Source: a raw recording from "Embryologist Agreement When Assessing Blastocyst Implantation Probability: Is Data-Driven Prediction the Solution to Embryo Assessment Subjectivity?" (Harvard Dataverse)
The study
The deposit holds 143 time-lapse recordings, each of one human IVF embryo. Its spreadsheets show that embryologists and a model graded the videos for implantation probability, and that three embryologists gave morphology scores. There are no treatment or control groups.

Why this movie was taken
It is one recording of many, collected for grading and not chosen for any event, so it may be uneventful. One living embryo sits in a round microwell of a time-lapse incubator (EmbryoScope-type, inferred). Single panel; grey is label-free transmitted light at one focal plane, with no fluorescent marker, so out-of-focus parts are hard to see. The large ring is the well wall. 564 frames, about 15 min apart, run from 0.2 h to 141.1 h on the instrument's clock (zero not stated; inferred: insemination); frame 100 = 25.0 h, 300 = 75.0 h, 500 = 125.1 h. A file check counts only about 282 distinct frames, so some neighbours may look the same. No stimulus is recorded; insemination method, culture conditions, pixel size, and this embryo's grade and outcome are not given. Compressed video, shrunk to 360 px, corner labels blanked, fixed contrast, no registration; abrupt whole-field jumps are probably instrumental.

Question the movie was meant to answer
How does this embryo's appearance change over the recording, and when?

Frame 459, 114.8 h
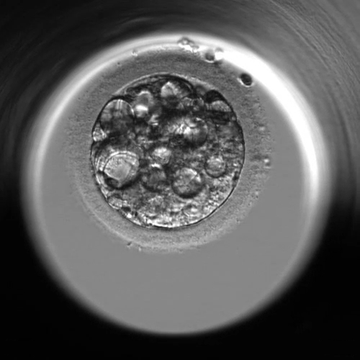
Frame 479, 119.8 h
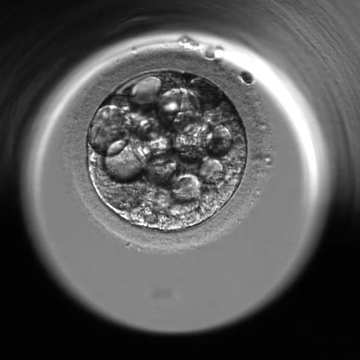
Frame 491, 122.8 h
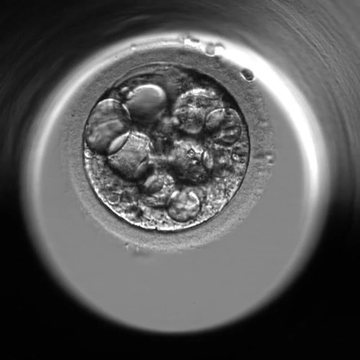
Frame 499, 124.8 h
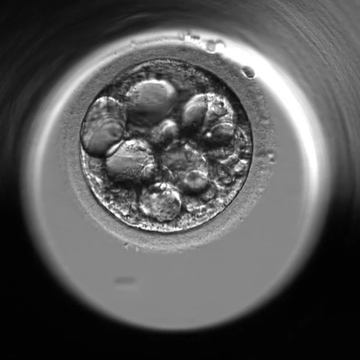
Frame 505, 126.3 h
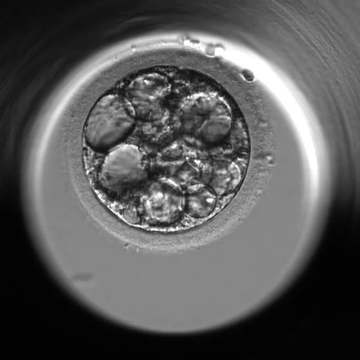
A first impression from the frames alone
Straight seams meeting at corners on the flank sphere suggest a multicellular lumen, not a vacuole in one cell. Seen: the sphere carries straight, angular lines. A faceted contour lies inside it at 112.6 to 114.8 h, two lines meet at a corner at 116.6 h, a Y-like meeting of lines appears at 120.6 h and a straight line at 124.6 to 124.8 h. Known: borders between thin epithelial cells viewed face-on look like straight segments meeting at three-way junctions, whereas the membrane of a vacuole inside one cell has no such junctions. Inference: at least this compartment may be a small lumen lined by several stretched cells. That would weaken the notes' vacuole reading and support several lumens forming in parallel. The lines could instead be membrane folds, or borders of outer cells at another depth.

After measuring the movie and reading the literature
Angular seams seen through an embryo's fluid bubble
In one human embryo starting to fill with fluid, one large round bubble briefly shows straight lines meeting at corners; they look like cell edges, but this single-plane movie cannot tell whether those cells line the bubble or lie above or below it.

The tests that would settle this claim, the depth of the lines and a membrane or junction label, cannot be run on a single-plane unlabelled movie. What follows is an appearance and its possible meanings.

As this human embryo begins to fill with fluid (about 105-125 h), it swells into many round clear compartments. One, on the left flank, grows from roughly 10 px in radius at frame 415 to 24 px at frame 501. The first reader saw straight lines meeting at corners in it and suggested junctions between cells lining a small lumen.

The lines are real. Three edges meet clearly in 7 of 50 frames (460-466, consecutive), with a faceted field before and other polygons after. This was seen in 1 of 5 large compartments inspected and 1 of 4 embryos. The Y at 120.6 h is weaker than described; the line at 124.6-124.8 h is present. No frames are repeated. Some measurements do not help: ridge strength is no greater than in ordinary tissue, and interior correlation beats its control in only 17 of 50 steps, although in all six from frames 460-465.

What the lines belong to is open. Transmitted light adds up structures at different depths, and this projection alone could place a neighbour's edge inside the sphere. Edges at another depth do show across round bodies at frame 563 and in GLPD_224. The seam pattern is also replaced within about 30-45 min while the sphere remains, and a dark area under the seam seems to run beyond the rim, though the measured edge fades there. Against superposition, the junction moves with the sphere within 2 px in 7 of 7 frames. A known superposed edge also kept within 4 px of its overlying cell, so this is weak evidence. Earlier chained tracking was mixed.

For a multicellular lumen, undoubted blastocoels in two other embryos have similar straight edges and corners. I put superposed neighbouring edges at 45%, a multicellular lumen at 42%, and folds of one vacuole at 11%; these are judgements. The argument that a vacuole cannot show three-way junctions holds for its own membrane, not for what is seen through it.

The nearest paper opened, PMC6912163, shows mouse blastocoels starting as several pockets, with intracellular lumens also present; human embryos also carry large vacuoles (PMC9627164). At most, label-free seams in one large human compartment are new. The dataset record mentions none of this, and the source paper could not be read.

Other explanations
1) Small lumen lined by several stretched cells (the first reader's reading), about 42%. For: a three-edge meeting with different tones on either side in seven consecutive frames; co-motion with the sphere in 7 of 7; similar straight edges and corners in undoubted blastocoels of 2 other embryos; timing (about 105-125 h) fits cavitation, and mammalian blastocoels can begin as several pockets (mouse). Against: rapid replacement of the pattern; the outer outline stays round by eye, whereas the undoubted cavities look angular; no three-edge meeting in the other four compartments; no depth or membrane information. Missing test: junction or membrane stain.
2) Large vacuole in one cell with dents, folds or pressure facets on its own membrane, about 11%. For: round when small, smooth growth, many similar spheres; vacuoles of 5-86 micrometres are reported in day 3-4 human embryos. Against: three-way meetings are not expected of one membrane. A smooth vacuole with superposed lines falls under the best explanation, so the vacuole reading is not refuted.
3) Compression, interlacing or focus artefact, about 2%. Against: lines persist and move coherently; empty medium scores 0.1-0.2. Compression or rescaling could soften lines but is unlikely to create moving corners.

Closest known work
Nearest opened: PMC6912163 (passages): mouse blastocyst; several fluid pockets at the base of trophectoderm cells, microlumens that coalesce over 2-3 h, vesicle secretion, and apicosome-like intracellular lumens. Same: several compartments before one cavity, and intracellular and intercellular forms coexist. Differs: mouse, fluorescent membrane and actin labels. Left as new at most: label-free seams in one large, long-lived compartment of one human embryo.
PMC8445475 (passages opened): coarsening theory for microlumens at cell contacts, with mouse, rhesus and C. elegans examples; a model, no face-on seams.
PMC9627164 (opened in part): vacuoles in day 3-4 human embryos, 5-86 micrometres, up to 30 per embryo, called intracellular by appearance; no internal seams in the parts read.
PMC13287814 (passages opened): human blastoids; intracellular vacuoles appear to release into microlumens; micrometre scale.
PMC10656516 (abstract only): microlumens in adhering vesicles; physical analogue.

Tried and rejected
Ridge strength as proof: does not separate the sphere from tissue texture (a check failed on a function argument). Automatic outline roundness: contours jumped between rim and seams and were wrong on controls, so not used. Chained patch motion over frames 460-469 was mixed: seam (+6,+5), left rim (+3,+2), bottom rim (0,+1), top rim (+6,-2) px (summed); it drifts and includes the frames where the seam fades. The fixed-template version gives co-motion, but the junction template still scores 0.76-0.89 in frames 457-459 and 467-472 where the pattern differs, so it does not prove identity, and the superposition control also co-moves. Edge continuity across the rim: not shown by column steps. Frame 563 control: tracking lost the line inside the circle, so that control is visual. Tracing to one mother cell: a ringed cell at frames 390-398 is nearby but could not be linked securely. Later fate: the compartment looks subdivided from frame 511 and rearranges by 537, but overlap cannot be separated from a septum. A last literature search was refused, quota spent.

